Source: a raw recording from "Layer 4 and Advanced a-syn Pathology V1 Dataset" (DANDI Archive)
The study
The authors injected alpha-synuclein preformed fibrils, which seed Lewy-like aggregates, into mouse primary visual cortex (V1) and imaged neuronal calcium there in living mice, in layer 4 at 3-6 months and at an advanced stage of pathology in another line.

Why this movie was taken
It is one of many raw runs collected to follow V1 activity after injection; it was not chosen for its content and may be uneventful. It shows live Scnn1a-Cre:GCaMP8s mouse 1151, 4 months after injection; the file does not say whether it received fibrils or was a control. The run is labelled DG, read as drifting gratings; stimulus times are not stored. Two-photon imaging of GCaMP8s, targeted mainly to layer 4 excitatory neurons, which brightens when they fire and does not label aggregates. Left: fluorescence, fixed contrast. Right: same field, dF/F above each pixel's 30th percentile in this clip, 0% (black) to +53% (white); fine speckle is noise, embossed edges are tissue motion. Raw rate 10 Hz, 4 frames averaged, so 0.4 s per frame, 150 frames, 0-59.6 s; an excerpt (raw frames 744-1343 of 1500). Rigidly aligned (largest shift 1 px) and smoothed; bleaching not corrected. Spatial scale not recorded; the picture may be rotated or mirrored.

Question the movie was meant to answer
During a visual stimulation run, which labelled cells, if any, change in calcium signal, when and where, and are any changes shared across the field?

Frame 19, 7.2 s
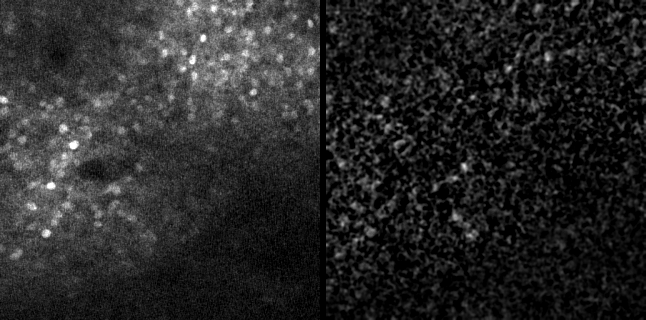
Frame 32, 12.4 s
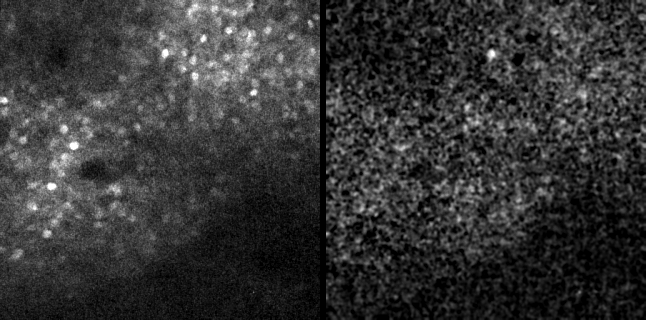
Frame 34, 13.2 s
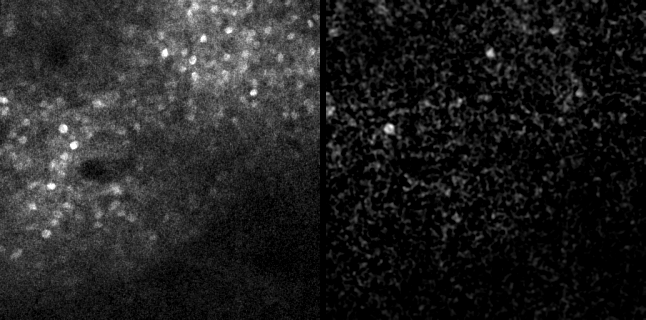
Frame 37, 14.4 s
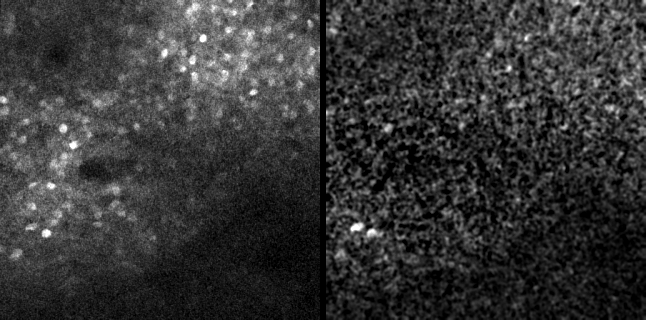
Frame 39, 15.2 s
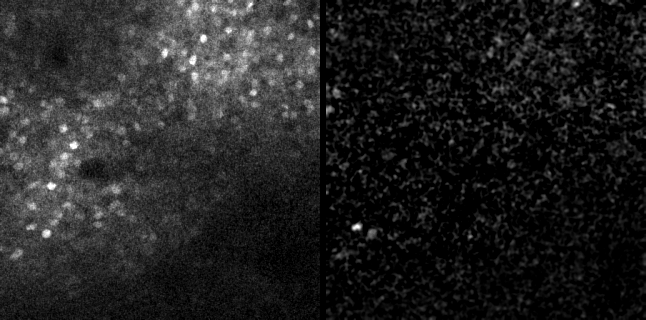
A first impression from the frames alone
A smaller second rise often follows the main shared rise by about 1.6 s. The notes treat the extra rises as irregular. Lined up with the main peaks they share a lag: 6.4 to 8.0 s, 10.8 to 12.4 s, 14.4 to 15.6 s, 17.6 to 19.2 s, 26.4 to 28.0 s, 38.0 to 39.6 s and 42.8 to 44.4 s, or 1.2-1.6 s each. Several second rises have a different patch balance from the main one (19.2 and 28.0 s more on the vessel side, 8.0 and 39.6 s away from it). V1 can respond to stimulus offset as well as onset, so a grating lasting about half the 4 s cycle could give this pattern, with on and off drive reaching partly different local groups. The offset reading is inference. The 9.2 s rise does not fit, and several cycles show no clear second rise.

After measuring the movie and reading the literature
Extra brightenings between visual beats are not reliably timed
In one mouse's visual cortex the extra small brightenings between four-second visual beats are real, but they do not reliably follow at 1.6 seconds; only the balance between two patches varied unusually at that moment, in a handful of cycles, and this did not recur in another run from the same mouse.

The decisive test, aligning to grating onset, offset and direction over the whole raw run, cannot be done: stimulus times are not stored. What follows is from 15 cycles at 0.4 s per frame in one run.

Layer 4 brightens across the field every 4 s. The 0.25 Hz rhythm holds 38% of neuropil variance, and it appears in 4 of 4 other DG runs but not in the spontaneous run. The signal scales with local labelling, so a light leak does not explain it.

The first reader's seven extra rises are there: 7 of 7 as a local peak in at least one patch, 5 of 7 in the whole field. The four stated patch biases are right.

The claim of a second rise at a shared lag mostly fails. The fold has one peak in each patch, and 1.6 s after it the field is at its lowest. Aligning to actual maxima gives no positive rise there. At that phase, 4 of 14 cycles have a left peak, 5 of 14 a right peak and 3 of 14 a whole-field peak, as in surrogates. The seven rises spread over 0.8-2.0 s after the mean peak phase. Because a next peak cannot come before 0.8 s at this sampling, lags near 1.6 s are common by default. The lag preference recurs in 0 of 4 other DG runs.

Three things go the other way. With a stricter peak threshold the fraction at 1.2-1.6 s looks raised (p 0.017-0.053, 7-8 events). Ten cells were active in two second rises, against 3.2 by chance, though none in three. Most important, the left-right balance varies between cycles about twice as much 1.2-1.6 s after the peak as over the cycle (any-lag p 0.003 or 0.024, depending on the null). It rests on few cycles, falling to 1.07 without four of 14, weakens with plain image halves, and is absent from the same mouse's other run; one other mouse shows something similar slightly later. It was found late and is uncorrected. It fits a late response that favours different patches on different trials, but equally a direction-dependent decay. Occasional bumps would often be missed by the fold: a 6% bump in half the cycles was found 17% of the time.

Nearest in print is delayed reactivation after flashed gratings in mouse V1; ON/OFF clustering is also known there. No source paper was found.

Seen: a 4 s response with extra, patchy rises. Untested: their cause, including stimulus offset and any link to fibrils. I conclude that a regular second rise is not supported, most likely selection plus sampling (about 58%), with a trial-varying late patch response the main open rival (about 27%).

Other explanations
1. Trial-dependent late or offset response that favours different patches on different trials (e.g. by grating direction). For: left-right variance locked at +1.2-1.6 s; 8.0 and 39.6 s maps alike (r=0.69), 19.2, 28.0, 44.4 s alike (r 0.25-0.37); 10 cells active in two of the second rises against 3.2 by chance. Against: no mean second peak, few cycles, not in the same mouse's other run, no cell active in more than 2 of 7, 0-1 of 194 cells two-peaked in both halves. About 27%. It could be offset, late onset or direction-dependent decay; these cannot be separated without stimulus times.
2. Delayed reactivation after onset (PMC4537103). Same support, no specific test. About 6%.
3. Separate cell groups at different cycle phases. For: two clusters in rec_16238761, about 1.2-1.5 s apart. Against: reliable cells here mostly peak 0 to +0.8 s after the neuropil, none at +1.2 or +1.6 s. About 5%.
4. Motion, focus or brightness artefact. For: largest rises reach dim regions. Against: patches move oppositely, signal scales with label, drift at most 1 px. About 4%.

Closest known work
Nearest: PMC4537103 (opened, passages): in awake mouse V1 a flashed grating gives an early response and a late reactivation starting hundreds of ms later and lasting about 2 s. Same: two-phase V1 response to a grating. Differs: stimulus-aligned patch recording and Fura-2 in layer 2/3; here no aligned mean second peak. Left as new if real: only a trial-varying patch imbalance in layer 4 at that delay, shown in 1 run.
PMC9072422 (opened, passages): mouse V1 has clusters of ON and OFF cells; makes local groups plausible, but is receptive-field mapping.
PMC6971207 (opened, passages): Scnn1a-Cre layer 4 neuropil responses to gratings; passages read report no offset peaks.
PMC7092962 (opened, passages): about 90% of layer 4 cells respond to drifting gratings; fits the paced response.
PMC8643497 (opened, passages): hyperreactivity after fibril seeding, in S1 with whisking.
PMC10849505 and PMC11507930: opened, no matching result in passages read.

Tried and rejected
Uniform light leak: rejected. 0.5 Hz harmonic (4.0x neighbours overall, 5.4x right) as proof of two peaks: rejected, the fold is a skewed single peak. One shared map for the 7 second rises: not different from random frames. Fixed-phase peak excess: null in left, right, whole field and left-minus-right. Left-right variance: kept as evidence against my reading, weakened by dropping cycles, by image-half patches and by the same mouse's other run.
Could processing produce it? I used the fluorescence panel, not the percentile dF/F. Four-frame averaging makes a cycle exactly 10 samples, so a next peak cannot come before 0.8 s and lags cluster on few values; the 60 s excerpt holds 15 of about 37 cycles. Both can make an apparent shared lag. Patch averaging can hide small cell groups. The high-pass filter is not the cause of the variance result (linear detrend only: 1.97, any-lag p 0.015 and 0.010).

